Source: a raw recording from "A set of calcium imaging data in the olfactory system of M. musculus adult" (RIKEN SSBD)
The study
In vivo two-photon GCaMP imaging of the adult mouse olfactory system, from sensory neurons to mitral/tufted (M/T) cells. The collection compares activity during nasal airflow (natural breathing, artificial sniffing or continuous flow) and during odors at several dilutions.

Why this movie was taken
It is one recording of the odor series, not chosen for what it shows. A living, tracheotomized mouse expresses GCaMP3 (brighter when calcium rises) in M/T cells of the olfactory bulb; that these are dendrites in glomeruli is inferred. Odor: eugenol, 1:1000 (from the file name). Artificial sniffing, one cycle per 0.6 s, is inferred. Stimulus times were not recorded; onset near 55 s is inferred from signal timing in sampled trials of the series, and the end is unknown. Both panels show the same 509 x 509 µm field. Left: fluorescence in gray. Right: dF/F against the mean of 48-53 s (black no change; red, yellow, white increases; blue, cyan decreases), blurred by 4 µm. The 88 frames, 0.429 s apart, cover 39.9-77.3 s of an 81 s recording, as a 3-frame running mean. Single sniffs are not resolved, and flicker or banding may be aliasing. Motion and bleaching are uncorrected.

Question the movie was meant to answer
Does M/T-cell calcium signal change around the inferred odor time, and if so where, when and in which direction?

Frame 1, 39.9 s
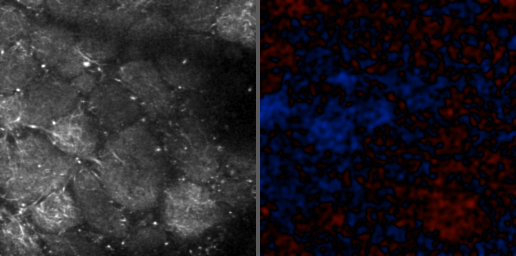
The mitral and tufted (M/T) cells of the olfactory bulb appear here through their GCaMP3 signal, in what are probably their dendritic tufts. The tufts pack into rounded glomeruli, from about 40 µm across in the smallest to about 175 µm along the largest, separated by darker borders, with brighter processes running between some of them. From other work, each glomerulus collects axons from sensory neurons expressing one odorant receptor. Those axons release glutamate onto M/T dendrites, while periglomerular and short-axon cells supply inhibition within and between glomeruli. An odor can therefore raise calcium in some glomeruli and lower it in others, and airflow alone can drive activity: in other rodents about half of glomeruli receive airflow-evoked sensory input, by amounts that differ between glomeruli (PMC13116878). Eugenol will test which glomeruli change and in which direction.

About 15 s before the inferred odor onset, M/T cells are at rest but not silent. Calcium sits slightly above the later reference level in one strongly labelled glomerulus, and slightly below it in a few others, including a bright one pressed against a large dim glomerulus, and some of its dimmer neighbours. Because these weak offsets follow glomerular outlines, they probably reflect slow shared fluctuations in ongoing, perhaps sniff-driven, activity, though bleaching or slight focus drift could contribute. Resting brightness mainly reports expression and tuft density as well as calcium, so it does not predict which glomeruli will respond.

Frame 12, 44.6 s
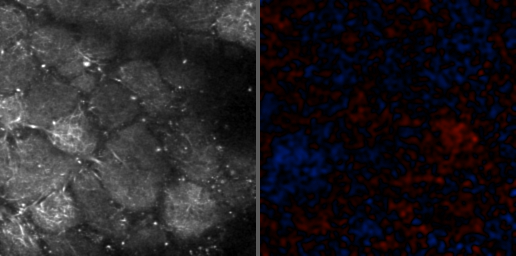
M/T-cell dendrites keep fluctuating weakly, with no sustained response, as expected before the inferred odor onset. Calcium in the bright glomerulus rises from about 8% below to about 5% above the reference within about a second, then returns close to it. The strongly labelled glomerulus that began above reference also settles back. At 42.5 s the large central glomerulus is below reference while its neighbours are above it. By 44.6 s the large glomerulus beside the bright one has dipped, while a dimmer one across the field is modestly raised, as it was in several earlier moments.

These reversals make bleaching, which I offered earlier, an unlikely main cause. Opposite signs in adjacent glomeruli also argue against a field-wide brightness change. The glomeruli probably receive partly independent ongoing input, perhaps airflow-driven and shaped by local inhibition, but aliased sniff rhythms or small focus shifts could contribute. An odor response must therefore be larger or longer-lasting than these swings.

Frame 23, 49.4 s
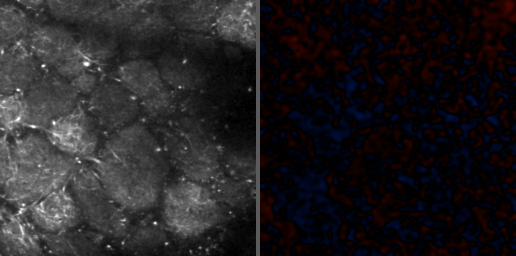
M/T-cell dendrites are still at baseline, and their ongoing activity stays weak, local and reversible. In the large glomerulus beside the bright one, calcium is below reference at 44.6 s, slightly above about a second later, clearly above at 48.5 s, and back at reference by 49.4 s. At 47.6 s the bright glomerulus is below reference while this large neighbour is rising. The dimmer glomerulus across the field stays modestly raised through most of the interval, then returns to reference.

The sharp limit of the 48.5 s rise at the glomerular border suggests that M/T tufts sharing one receptor-specific input rise together, probably through common sensory drive and coupling within the glomerulus. Reversals within about a second could be sniff-driven calcium seen through aliasing, so their apparent rhythm cannot be trusted. The quieter map at 49.4 s is not evidence that activity fell, because this moment lies within the reference period.

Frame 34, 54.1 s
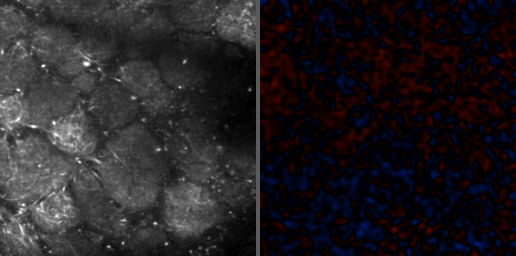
M/T-cell dendrites remain at baseline up to 54.1 s, with no sustained rise or fall that could mark an odor response. In the large glomerulus beside the bright one, calcium is below reference at 51.1 and 52.4 s, slightly above at 53.2 s, then near or slightly below again. A strongly labelled glomerulus across the field rises weakly at 51.9 and 53.2 s without holding the increase.

By 54.1 s, weak increases span several glomeruli and their borders in one half of the field, while much of the other half is slightly lowered. This weakens my earlier emphasis on independent glomerular input: some reversals are probably a shared sniff rhythm sampled at different phases as the scan crosses the tissue. With the inferred 0.6 s sniffs, aliasing would give an apparent cycle near 1.5 s, and several glomeruli indeed fluctuate with that period, their phase shifting with their place in the scan. Frame averaging would shrink a true sniff signal to about a fifth, so these small swings probably hide larger airflow-driven ones. Eugenol-driven input is not yet detectable.

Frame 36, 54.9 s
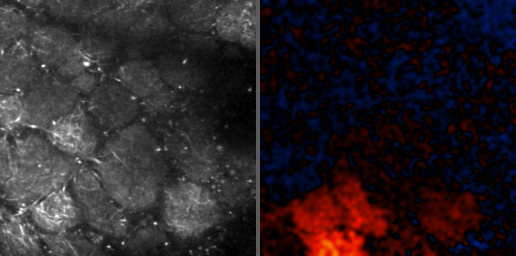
Eugenol-evoked input has probably reached the bulb. M/T dendrites in a cluster of neighbouring glomeruli raise calcium together, far above the ongoing swings, with no clear precursor at 54.5 s. By 54.9 s the rise is strongest in a dim glomerulus cut by the field edge, at nearly 40%, and clear in a densely branched glomerulus and the dim tufts beside it. This densely branched glomerulus is a different one from the bright glomerulus followed through the baseline, which has not changed. The rise is weaker in the separate, strongly labelled glomerulus across the field.

The adjoining large glomeruli stay near or slightly below reference, even in parts scanned at the same moment, so the active area largely stops at their borders. This fits sensory axons with eugenol-sensitive receptors releasing glutamate onto particular tufts, rather than a field-wide sniff or focus change. The strongest response is in weakly labelled tufts, so resting brightness did not predict it.

Frame averaging blurs the onset, and these glomeruli lie in the part of the field scanned last, so others may only appear late. The faint decreases elsewhere match baseline flicker, so they are not yet evidence of inhibition.

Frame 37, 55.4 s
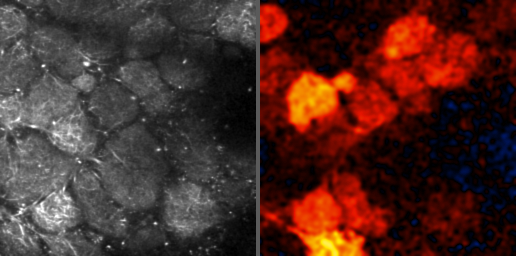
Eugenol-evoked excitation now engages M/T dendrites in a second set of glomeruli, in the half of the field that was near reference at 54.9 s. Calcium rises most in a large glomerulus and the tiny one touching it, and more moderately in several neighbours and a distant edge glomerulus. Some of these tufts, faint at rest, now stand out in raw fluorescence. The first cluster strengthens too: its edge and densely branched glomeruli roughly double their rise.

The pattern is selective: the bright glomerulus pressed against the most active large one rises only about 13%, against nearly 60% beside it, and the two big central glomeruli stay near reference. Several receptor types therefore probably respond to eugenol, with their sensory input largely confined to their own glomeruli. The apparent half-second delay probably reflects odor arriving mid-scan, after this half of the field had been scanned, so it need not mean spread between glomeruli.

The separate, strongly labelled glomerulus keeps its weak rise, near 8%, so its response is small but has now outlasted one frame.

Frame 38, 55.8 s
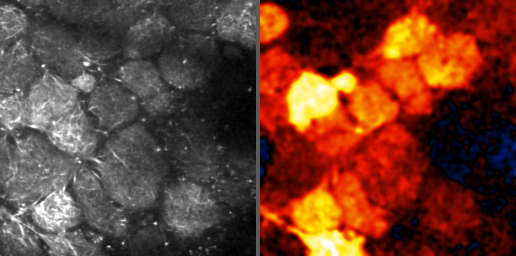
Eugenol-evoked excitation is still building in the M/T dendrites that already responded, and weaker responders are joining. The large glomerulus and the tiny one touching it rise most, nearly matching the edge glomerulus of the first cluster, and the large one now stands out in raw fluorescence. Sensory input from successive sniffs, slow GCaMP3 kinetics and the frame averaging probably all contribute to this ramp.

The adjoining bright glomerulus is now moderately raised, by about a third. The two big central glomeruli, which were near reference half a second ago, are weakly raised, one by about 20% and the other by about 14%, both beyond baseline flicker. The newly raised central tufts largely follow their glomerular outline, which favours weaker or later receptor input over stray light, although lateral excitation or a shared sniff phase is possible.

Response strength is therefore graded across glomeruli. A dim region at the side of the field stays at or barely below reference, within its baseline flicker, so it gives no evidence of inhibition.

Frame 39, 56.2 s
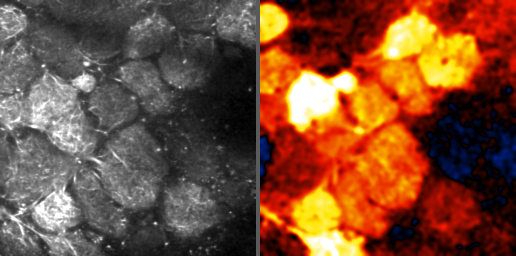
Eugenol-evoked excitation now fully includes one big central glomerulus, whose M/T dendrites go from weakly to clearly raised, by about 46%, across almost its whole outline. The rise steps down sharply at its border: the other big central glomerulus is raised only about 18%, and the tissue on its far side stays near or below reference. This supports receptor-specific input over stray light or a field-wide sniff.

The central glomerulus lies between the two groups that responded earlier, yet rose after both. Part of it shares scan lines with first-cluster tufts that began rising about 0.9 s sooner, so scan order cannot explain its lag. Its receptor may bind eugenol more weakly and need more sniffs to drive the tufts, or local circuits may delay them.

The large glomerulus, its tiny partner and the pair across the field keep rising, while the first cluster, which appeared earlier, is slowing. Because the three-frame mean stretches any step over about a second, much of this ramp could be smoothing. The dim side region remains slightly low without clear deepening, so inhibition is still unproven.

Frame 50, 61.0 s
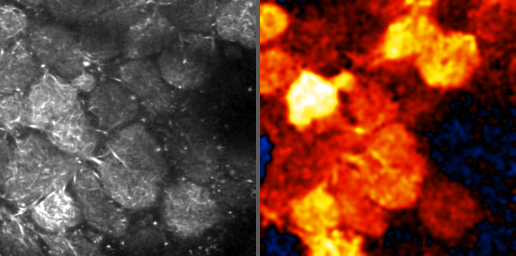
Eugenol-evoked excitation has passed its peak and is now declining at different rates across glomeruli. M/T calcium peaks around 56 to 57 s. The elongated glomerulus next to the strongly active pair then falls from about 60% to a weak but clear rise near 13% by 61.0 s, and the small round one beside it also drops to a weak response. The tiny glomerulus fades in raw fluorescence too, losing about half its rise. The large one touching it stays strongest and loses only about a fifth in raw fluorescence. The edge glomerulus of the first cluster falls by about a third, and the densely branched and raised central glomeruli each by about a quarter.

Uneven decay, especially between touching tufts, argues against bleaching or GCaMP3 kinetics alone. It probably reflects receptor-specific adaptation of sensory neurons, plus periglomerular inhibition of their terminals and of M/T dendrites. A falling odor concentration could also release weaker receptors first; the odor's end is unknown.

The other big central glomerulus holds a weak, persistent rise near 20%, perhaps from late or lateral input. The dim side region stays slightly low without clear deepening, so inhibition remains unproven.

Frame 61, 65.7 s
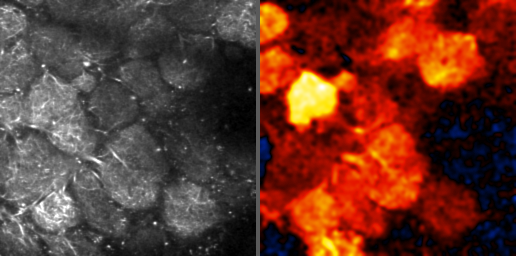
Eugenol-evoked excitation is fading slowly in most M/T dendrites, but it has not ended. Calcium in the large dominant glomerulus eases down by about a fifth, though it remains the strongest responder. The pair across the field diverges: one member drops from about 70% to 40%, while the glomerulus touching it falls only from about 60% to 47%, so their rank reverses. The first cluster and the tiny glomerulus also weaken, whereas the raised central glomerulus barely changes. The elongated glomerulus beside the pair has stopped falling and keeps a weak rise.

No step-like fall marks odor removal. A decline over seconds is slower than GCaMP3 decay alone would usually give, so sensory input probably continues. Adapting receptor neurons and sustained presynaptic inhibition could shrink it, as could eugenol clearing slowly from the nasal mucus. The different rates again argue against bleaching alone.

The weak rise in the other big central glomerulus persists, at about 15 to 20%. The dim side region still does not deepen, giving no new support for inhibition.

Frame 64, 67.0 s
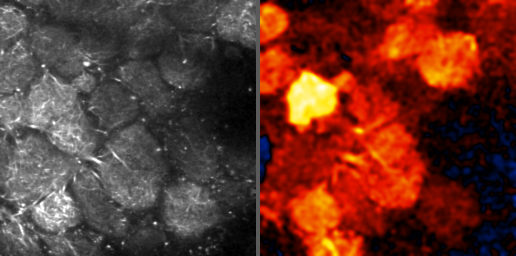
Eugenol-evoked excitation is held in a slowly fading plateau, with no clear onset or end over this 1.3 s. M/T tufts of the dominant glomerulus stay strongly raised, the pair across the field eases at most slightly, and the raised central glomerulus holds near a third above reference. Calcium in the densely branched glomerulus dips at 66.1 s and recovers by 67.0 s, a swing no larger than baseline flicker. Sensory input therefore probably continues, with adaptation and presynaptic inhibition still trimming it.

The other big central glomerulus keeps its weak rise, with flicker, and the elongated glomerulus beside the pair also stays slightly raised.

Thin processes between the central glomeruli appear more raised than the tufts around them. These could be active dendrites. The tissue here holds still to within about 0.3 µm sideways, so a lateral shift is an unlikely cause, although a small change in depth could contribute. The dim side region drifts slightly toward reference, giving no support for growing inhibition.

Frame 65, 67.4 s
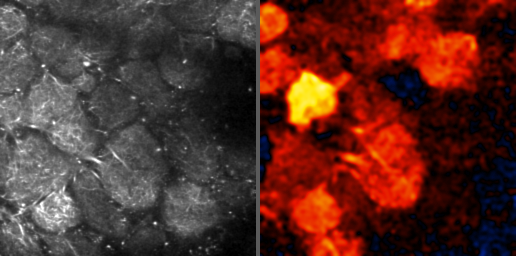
Eugenol-evoked excitation weakens across most M/T tufts within this single 0.43 s step. The dominant glomerulus loses about a quarter of its rise, its largest step down since the peak, the pair across the field and the densely branched glomerulus slip, and several weak responders lose most of their remaining rise. The raised central glomerulus falls less and now stands out more sharply from its neighbours. Because each frame averages three scans, the true drop is probably steeper. Odor-driven input is probably starting to fall, although one frame cannot exclude sniff phase or a small focus change.

The elongated glomerulus bordering the pair across the field goes from a weak rise of about 11% to just below reference, and the decrease follows much of its outline. If its weak odor drive has just been lost, inhibition recruited by active neighbours, acting on its sensory terminals or M/T dendrites, could pull it below baseline. This is a better candidate for suppression than the noisy, dim side region, but one frame is not enough: the dip must persist beyond baseline-sized flicker.

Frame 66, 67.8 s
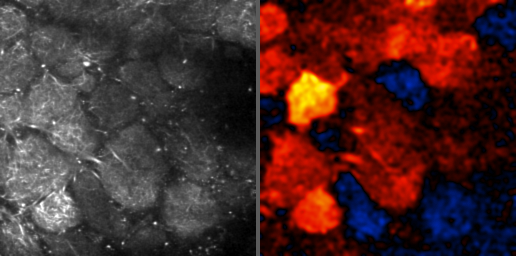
M/T dendrites in several glomeruli now lose calcium to below their pre-odor level, while eugenol-evoked excitation persists elsewhere. The decrease in the elongated glomerulus beside the pair deepens and fills more of its outline. The dim glomerulus wedged between the densely branched and raised central ones switches from weakly raised to lowered, and the separate, strongly labelled glomerulus and one at the corner beyond the pair also fall below reference.

The raised central glomerulus drops sharply, more in one half, and the first cluster's edge glomerulus loses most of its rise. The dominant glomerulus falls by another fifth, the densely branched one nearly holds, and the other big central one keeps its weak rise, changing no more than baseline flicker.

Steep losses beside tufts that hold, across shared borders, argue against bleaching or a field-wide focus shift. Odor drive is probably falling, exposing periglomerular or short-axon inhibition, or a loss of airflow-driven input. However, the uneven fall within one glomerulus suggests that scan timing and sniff phase contribute, so suppression must still prove lasting.

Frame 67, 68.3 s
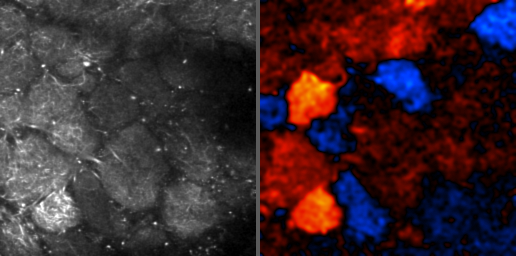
Eugenol-evoked excitation now collapses in most of the remaining M/T tufts, while the decreases below baseline deepen. In the pair across the field, the member next to the corner glomerulus falls almost to reference and fades in raw fluorescence, but its partner keeps part of its rise. The raised central and tiny glomeruli, the first cluster's edge glomerulus and the distant edge glomerulus also end near reference. The dominant glomerulus drops by about a third, whereas the densely branched one holds.

The elongated, corner and wedged glomeruli fall further, the first two to more than 20% below reference, and the bright glomerulus pressed against the dominant one, with tufts on the dominant one's other side, now joins them. These sharply bounded decreases support real suppression, and the near-simultaneous losses suggest odor-driven input is ending. Tufts that lose most of their rise within about a second also show that GCaMP3 can report a fall this fast. Lingering periglomerular inhibition, or sensory neurons left adapted and less responsive to airflow, could remove ongoing activity.

The separate, strongly labelled glomerulus eases slightly but stays below reference, so its weak dip remains uncertain. Overlapping frame averages also mean persistence is still only briefly tested.

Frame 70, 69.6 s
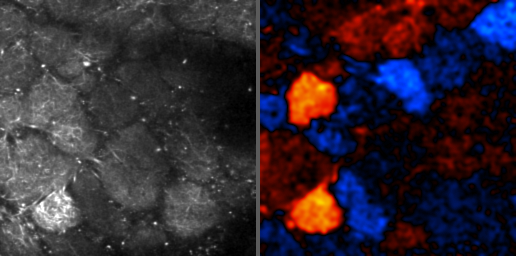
M/T tufts have split into two groups: two glomeruli hold eugenol-evoked excitation while several others stay suppressed. The dominant glomerulus stops falling. The densely branched one climbs, from 37% just after the general drop to about 54%, although its neighbours have lost their drive. GCaMP3 decay alone should keep lowering both, so their input probably continues, perhaps because sensitive receptors still respond to a falling or lingering odor. The climb may reflect release from inhibition that active neighbours had supplied, but nothing here measures that.

Elsewhere, loss of drive continues. The pair member beside the corner glomerulus crosses from near reference to below it, while its partner keeps a weaker rise. The raised central glomerulus settles at reference, and the other big central one loses most of its weak rise.

The elongated, corner and wedged glomeruli and the bright one beside the dominant glomerulus stay low across frame averages that no longer overlap, which supports lasting suppression. The separate, strongly labelled glomerulus also stays about 6% below reference, a small but now repeated decrease. The pair member's reversal suggests that adapted sensory neurons deliver less airflow-driven input after excitation, though periglomerular inhibition could do the same.

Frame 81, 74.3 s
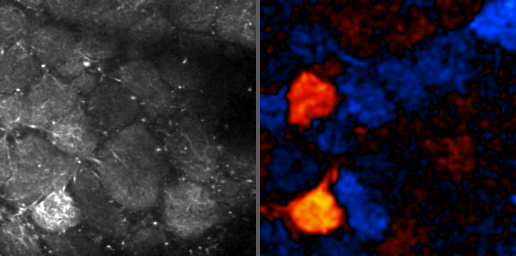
The suppressed M/T tufts are now separating by how fast they recover. Calcium in the elongated glomerulus climbs steadily from about 26% below reference to about 9% below, and its raw fluorescence returns, while the corner glomerulus stays strongly lowered and the wedged one barely changes. Suppression in the elongated glomerulus thus lasts seconds and reverses, as expected if adapted sensory neurons regain airflow sensitivity or periglomerular inhibition wanes, and bleaching cannot explain it.

A dim glomerulus between the dominant and elongated ones slides the other way, below reference by about 71.3 s and still low. The other big central glomerulus also ends slightly low, and the pair's still-raised member fades.

The two excited glomeruli now differ: the dominant glomerulus is slowly falling again, while the densely branched one holds near 50 to 60%, along with raised processes at its edges that could be its own dendrites. Lingering eugenol on its receptors probably sustains it, though persistent M/T firing is possible.

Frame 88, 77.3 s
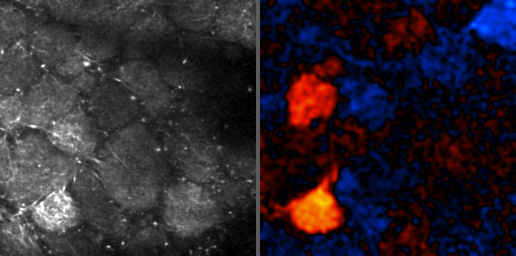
Suppression is lifting in several of the lowered M/T tufts, while eugenol-evoked excitation persists in two glomeruli. The elongated glomerulus is now only about 3% below reference, and the wedged one, which barely recovered before, climbs to about 6% below, mostly after 75.2 s. The bright glomerulus beside the dominant one returns from about 8% below to reference. The dim glomerulus between the dominant and elongated ones shows no clear recovery, and the corner glomerulus stays about 20% lowered. Different recovery rates would fit receptor populations regaining airflow sensitivity at different speeds, or uneven loss of periglomerular inhibition. Focus drift alone poorly explains this.

The other big central glomerulus also ends near reference, but its final rise is baseline-sized.

The densely branched glomerulus and its edge processes hold their calcium, and the dominant one shows no clear further fall, staying near 30%. More than 20 s after onset, this outlasts GCaMP3 decay, so lingering odor input or sustained M/T activity is likely. Eugenol thus probably changed calcium in both directions, by glomerulus, though its end time remains unrecorded.

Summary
Each glomerulus collects sensory axons carrying one odorant receptor, which excite M/T dendrites, while periglomerular and short-axon cells supply inhibition. From 39.9 to 54.5 s, M/T calcium fluctuated weakly and reversibly, in several glomeruli with the 1.5 s period expected of 0.6 s sniffs seen through aliasing. At 54.9 s calcium rose in a cluster including the densely branched glomerulus, and by 55.4 s in a second set including the dominant glomerulus; this order mostly reflects odor arriving mid-scan. One central glomerulus joined clearly only by 56.2 s. Calcium peaked around 56 to 57 s, then declined at different rates, as expected from receptor-specific adaptation and inhibition. At 67 to 69 s, excitation dropped in most tufts, and the elongated, corner, wedged and bright glomeruli fell below their pre-odor level, while the densely branched one climbed again. The odor was probably ending, but its end was not recorded. By 77.3 s the elongated, bright and, less completely, wedged glomeruli had recovered, the corner one remained low, and the densely branched and dominant ones were still raised.

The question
Yes: M/T calcium changes around the inferred odor time, in both directions. Increases begin at 54.9 s, spread across much of the field by 56.2 s, and remain strong at 61.0 s, with amplitudes that differ between touching glomeruli. Clear decreases appear at 67.8 s in the elongated and wedged glomeruli and persist in the corner one at 77.3 s. A second eugenol trial of the same field repeats the onset within a frame, the drop near 67 s, and the same excited, suppressed and persistent glomeruli. The movie answers where, when and in which direction clearly for calcium, but only partly for eugenol as the cause: neither trial is a blank, and timing is inferred. Weak early decreases are not separable from flicker. Sideways drift stays near 0.2 µm, so it does not explain the late ones, though a change in depth is not measured.

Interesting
1. The elongated, wedged, corner and bright glomeruli were excited first, then suppressed, in both trials. Glomeruli with stronger sniff-rate fluctuation before the odor tended to fall further (rank correlation -0.60 here and -0.66 in the second trial, leaving out the two that stayed raised). This favours loss of airflow-driven input, perhaps through adapted sensory neurons, but the wedged glomerulus fits poorly and lingering inhibition remains possible. The sequence is fairly certain, its cause is not. Imaging sensory terminals, stopping nasal airflow, and blocking GABA-B receptors would help separate these.

2. Response rank changed. The first cluster's edge glomerulus was among the strongest at the peak but had lost its rise by about 68.3 s, and by 69.6 s the densely branched glomerulus had overtaken the dominant one, partly by rising after the general drop. The second trial does the same. Identity may thus be read partly from time course. Trials across dilutions, with odor concentration measured in the airflow, would show whether receptor affinity, lingering odor or release from inhibition explains it.

3. The central glomerulus lagged by roughly a second, even compared with tufts on the same scan lines, and rose late in the second trial too. Weak receptor input or local inhibition could delay it. I am fairly sure of the lag but not of its length, because averaging blurs onset. Faster, sniff-locked imaging of terminals and tufts together would test this.

